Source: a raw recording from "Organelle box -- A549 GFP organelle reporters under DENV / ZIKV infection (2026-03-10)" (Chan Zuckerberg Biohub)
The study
Live A549 human lung adenocarcinoma cells, each well carrying one GFP-tagged organelle marker, were imaged in 3D every 6 hours on a spinning-disk confocal, in two uninfected wells, a Dengue-virus well and a Zika-virus well.

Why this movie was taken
It is one field of an uninfected control (well A2), one of 31 uninfected fields with this marker, collected for comparison with 16 Dengue and 16 Zika fields. It was not chosen for any event. Left panel: GFP-tagged H2BC21, a chromatin marker, as a maximum projection that may not span the cells' whole depth, gamma 0.7; the brightest parts can saturate. Right panel: label-free phase of the same field, one plane, reconstructed from brightfield. Grey level in both; 0.353 µm per pixel. Only 4 frames, at 0, 6, 12 and 18 h after the first, so cells can move, divide or detach unseen between them. No virus was added here, and no channel reports infection. Bleaching, drift and focus are not corrected. Fields of one well may overlap and are not independent replicates.

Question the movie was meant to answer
Without virus, what happens over 18 h to the number, position, shape and brightness of the labelled nuclei, and to the cells in phase?

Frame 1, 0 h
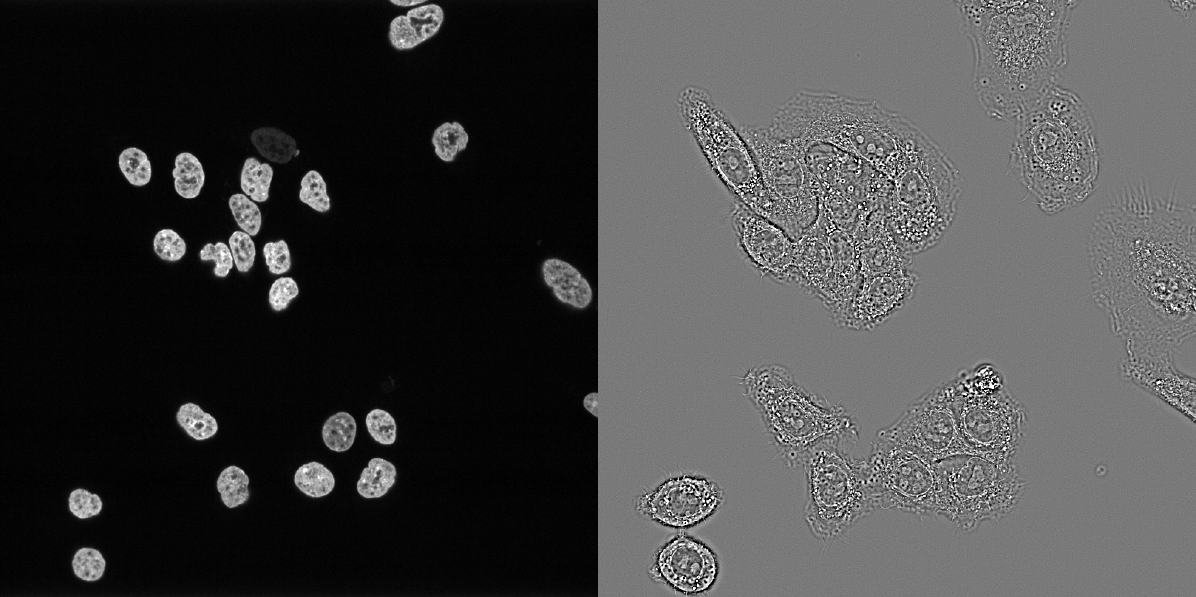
These are A549 lung carcinoma cells, an epithelial line that grows as spreading, cohesive islands. GFP-tagged H2BC21, a core histone H2B, is built into nucleosomes, so its signal follows chromatin: dark holes are mostly nucleoli, which hold little DNA, and bright specks and rims are probably compact heterochromatin. In other work, A549 cells divided about every 21 h (PMC4964947), so 18 h could include a division for many of them. This well sets the virus-free baseline of growth, movement, nuclear shape and death against which Dengue and Zika wells can be judged.

The population is now sparse and almost entirely in interphase. About two dozen nuclei, counting those cut by the edges, have textured chromatin, and none shows condensed mitotic chromosomes. Most cells lie flat in two islands with thin margins, 11 nuclei in the upper and 6 in the lower, with one narrow spindle-shaped cell attached along the upper island's flank. A few cells sit apart, one broadly spread with fine fibres at its edge. Two compact cells face each other across a narrow space spanned by a few fine fibres. They may be sisters, but their nuclei have open interphase chromatin and, at about 130 to 145 µm², are scarcely smaller than the typical 150 µm², so any division was probably not recent. Nuclear form already varies without virus: one nucleus is deeply lobed, a very large one at the border is split in two by a cleft, several are indented, and one is much dimmer, probably from lower tag expression. A granular clump on the lower island coincides with only a faint H2B smudge, possibly remains of a dead cell.

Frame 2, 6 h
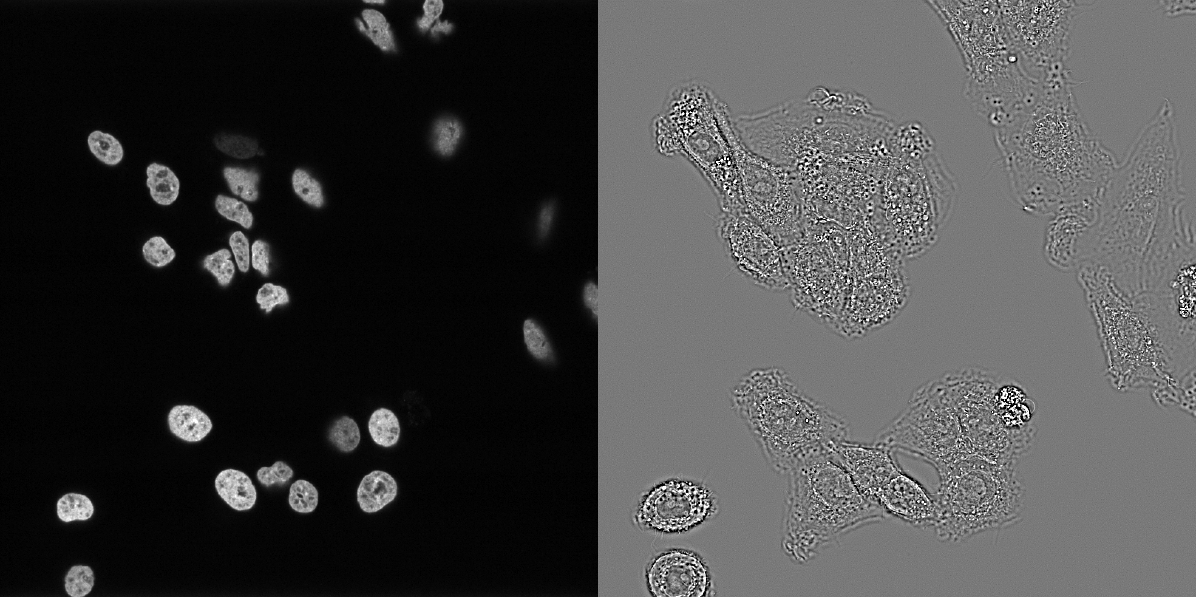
One cell of the lower island has probably divided unseen. Where a single large nucleus sat, two smaller ones lie close together, one of them pinched, inside two narrow, thick-edged cells that have not yet flattened among their neighbours; an open gap in the sheet lies against them, probably because they have not yet respread after rounding. Two nearby nuclei became larger and smoother, and their total H2B signal rose by about a third and two thirds while most upper-island nuclei dimmed. That fits growth with DNA replication better than flattening alone, although a projection of limited depth cannot settle it. The isolated pair moved about 5 µm further apart, both cells still compact, poorly spread and in interphase, and only a fine fibre trails between them. Such a fibre could be a retraction fibre as easily as a remnant of division.

The upper island keeps its 11 nuclei and holds together. Its spindle-shaped flank cell has shortened and broadened into the sheet, and coarse vesicles are now distinct on both sides of its nucleus. Several nuclei are slimmer or more angular, probably squeezed as crowded cells shift, and the deeply lobed one is now more compact, so nuclear shape changes without virus. On the sparser right side, cells moved and changed shape so much that identities are uncertain; softer, dimmer nuclei there are largely out of focus.

The granular clump moved with its faint H2B smudge, strengthening the dead-cell reading. A dense granular cell at the right edge still holds a nucleus with ordinary, uncondensed H2B signal, so it is more likely contracted than dying.

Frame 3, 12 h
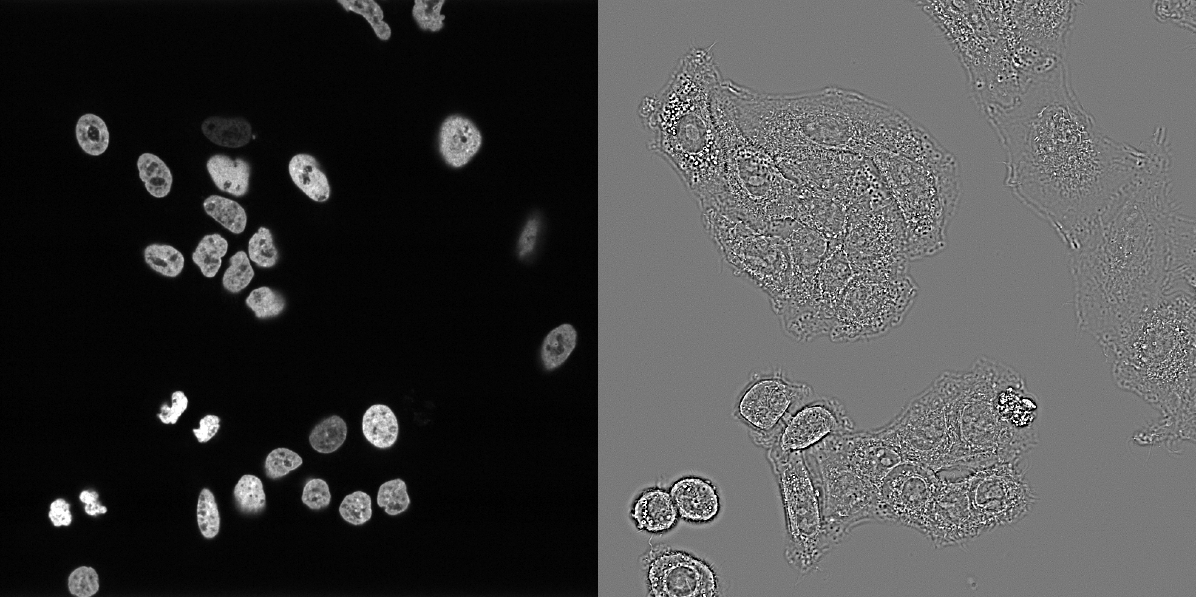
The lower island has moved into a wave of division. Its seven intact nuclei are now ten, best explained by three unseen mitoses, and one of the two isolated cells has divided too. Two sister pairs are very recent: their H2B is bright, compact and notched, as expected of chromatin still decondensing after anaphase, and each mass sits in its own rounded cell. Two clumped masses resemble dying nuclei, but paired, intact cells favour division. The other two pairs, less surely matched to their mothers, have textured interphase chromatin and mostly flattened cells, one daughter still narrow and thick-edged, so they probably divided earlier. Both large, smooth nuclei flagged at 6 h apparently divided, supporting growth before mitosis. The 6 h gap has been largely closed by its neighbours; a slit remains.

The same preparation shows elsewhere. On the sparse side, one rounded nucleus is about half again as large as at 0 h with roughly twice the H2B signal, as expected of a cell that has copied its DNA. The upper island keeps 11 nuclei, several fuller, while its margin is smoother and its footprint about a fifth larger than at 6 h, so these cells are growing and spreading without having divided. The dense right-edge cell is no longer recognisable, and nothing here shows that it died; the granular clump persists.

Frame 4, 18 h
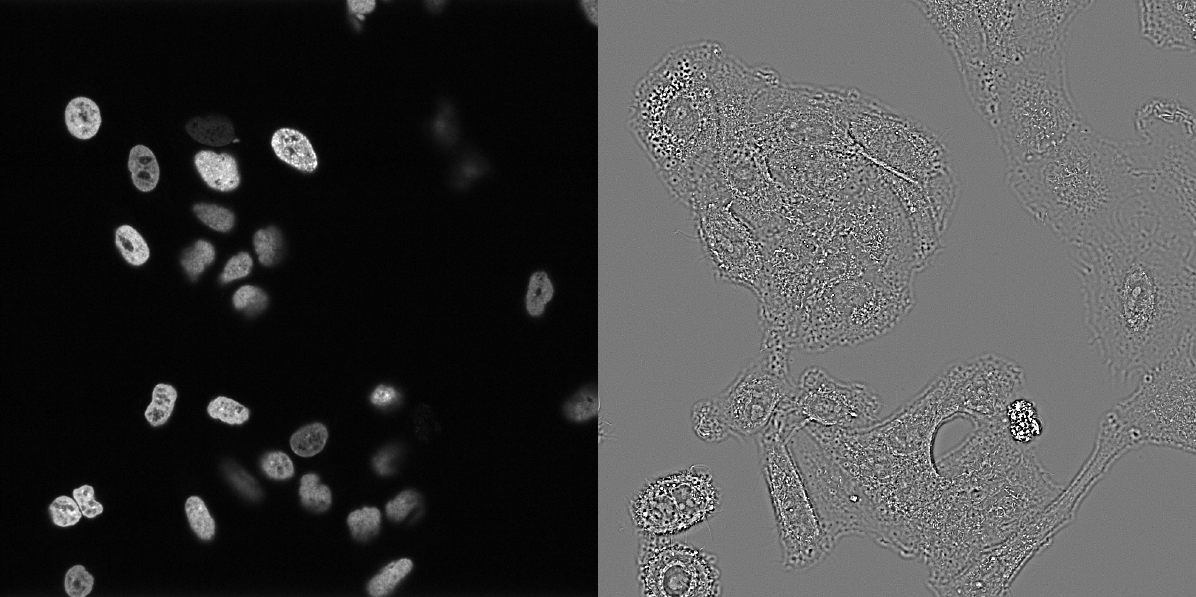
The sister cells from the 12 h divisions have returned to interphase. In the lower-island pair, both nuclei have enlarged by roughly half, nucleolar holes have reopened and the cells are spreading. Their H2B is dimmer per area while the total is about unchanged, as when the same chromatin loosens into a larger nucleus, although saturation at 12 h makes that comparison rough; this rules strongly against the dying-nuclei alternative. The isolated pair's chromatin has also reopened, but its nuclei now touch inside what looks like one oval cell with no visible boundary between them. The sisters may be tightly apposed, or cytokinesis may have regressed to leave a binucleate cell.

The brightest large lower-island nucleus has probably divided: two smaller, partly defocused ones flank its former place, beside a new gap in the sheet. On the sparse side, the enlarged nucleus has probably divided as well. Two faint, defocused nuclei stand where it was, each under its own granular patch of cytoplasm in phase, where there had been one.

The upper island still has 11 nuclei but is preparing to divide. Two have grown, and in one of them, sharply focused, total H2B is about two thirds above 0 h and the chromatin is coarse and beaded along the rim, so it may be approaching prophase. Other central nuclei blur from defocus, so their dimming is not evidence of H2B loss. The island has spread further, a spreading daughter now appears to bridge the islands, and an elongated cell reaches the lower one. The granular clump persists, without evidence of spreading death.

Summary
Uninfected A549 cells grow as cohesive islands whose members spread, shift and divide while staying attached. Tagged H2B marks each cell's passage through interphase and mitotic exit. At 0 h about two dozen interphase nuclei lay mainly in two islands. By 6 h one lower-island cell had probably divided, leaving two narrow daughters beside a gap, and two neighbours' nuclei had swollen and gained H2B. By 12 h the gap had largely closed, the island had risen from 7 to 10 nuclei, and one isolated cell had also divided. The newest sisters had compact, bright chromatin in rounded cells. At 18 h those nuclei were larger and dimmer with nucleolar holes reopened, and the lower-island sisters were spreading, showing normal return to interphase. Another lower-island cell, beside a new gap, and one on the sparse side had probably divided by then. The upper island kept 11 nuclei throughout while its footprint grew by about half, its cells rearranged and changed nuclear shape, and one nucleus ended large, with coarse chromatin, possibly near prophase. A granular clump with almost no H2B, probably a dead cell, persisted without evidence of spreading death.

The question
The movie answers partly. Nuclei rose from about 24 to about 33 across the four frames, from divisions plus traffic across the edges. The gain came mostly from the lower island (6, 7, 10, then 11 nuclei), most clearly between 6 and 12 h. Nuclei moved with their cells and varied from oval to lobed. H2B rose in nuclei that enlarged before division, was brightest in fresh sisters at 12 h and fell per area as they decondensed by 18 h; several other dim nuclei at 6 and 18 h are simply defocused. In phase, cells mostly stayed spread and attached, and no death was clearly caught. Six-hour gaps hide mitosis itself and make some lineages uncertain, and one field cannot give population rates or a virus comparison.

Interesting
1. The lower island divided repeatedly while the upper kept 11 nuclei. Crowding, clonal timing or chance could explain this. Upper-island nuclei that enlarged and gained H2B by 12 and 18 h suggest that at least some cells were later in the cycle rather than arrested. The contrast is clear, its cause unknown. Frequent imaging with a FUCCI cell-cycle reporter, plus EdU labelling across many islands, would test it.

2. The isolated sisters of 12 h appear at 18 h as touching nuclei within one oval cell. Cytokinesis may have regressed, giving a binucleate, tetraploid cell; tight apposition is the alternative. Another uninfected field of this well already has several touching nuclear pairs at 0 h, so close pairs are not unusual here. My confidence is low to moderate. A membrane dye, a midbody marker and imaging every few minutes would decide it.

3. The upper island's outermost left cell carries coarse vesicles around its nucleus. They were already present, tightly packed, when the cell was a narrow spindle at 0 h, were conspicuous by 6 h, and separated as it spread; whether their number rose is not established. They could be lipid droplets, lysosomes or lamellar bodies, which A549 cells form in long-term culture (PMC5085087); identity is a guess. Neutral-lipid and LysoTracker dyes would distinguish them. This matters because dengue capsid protein gathers on lipid droplets and infection raises their number in other cells (PMC2760139), so an uninfected cell this vesicle-rich is a caution when reading the virus wells.

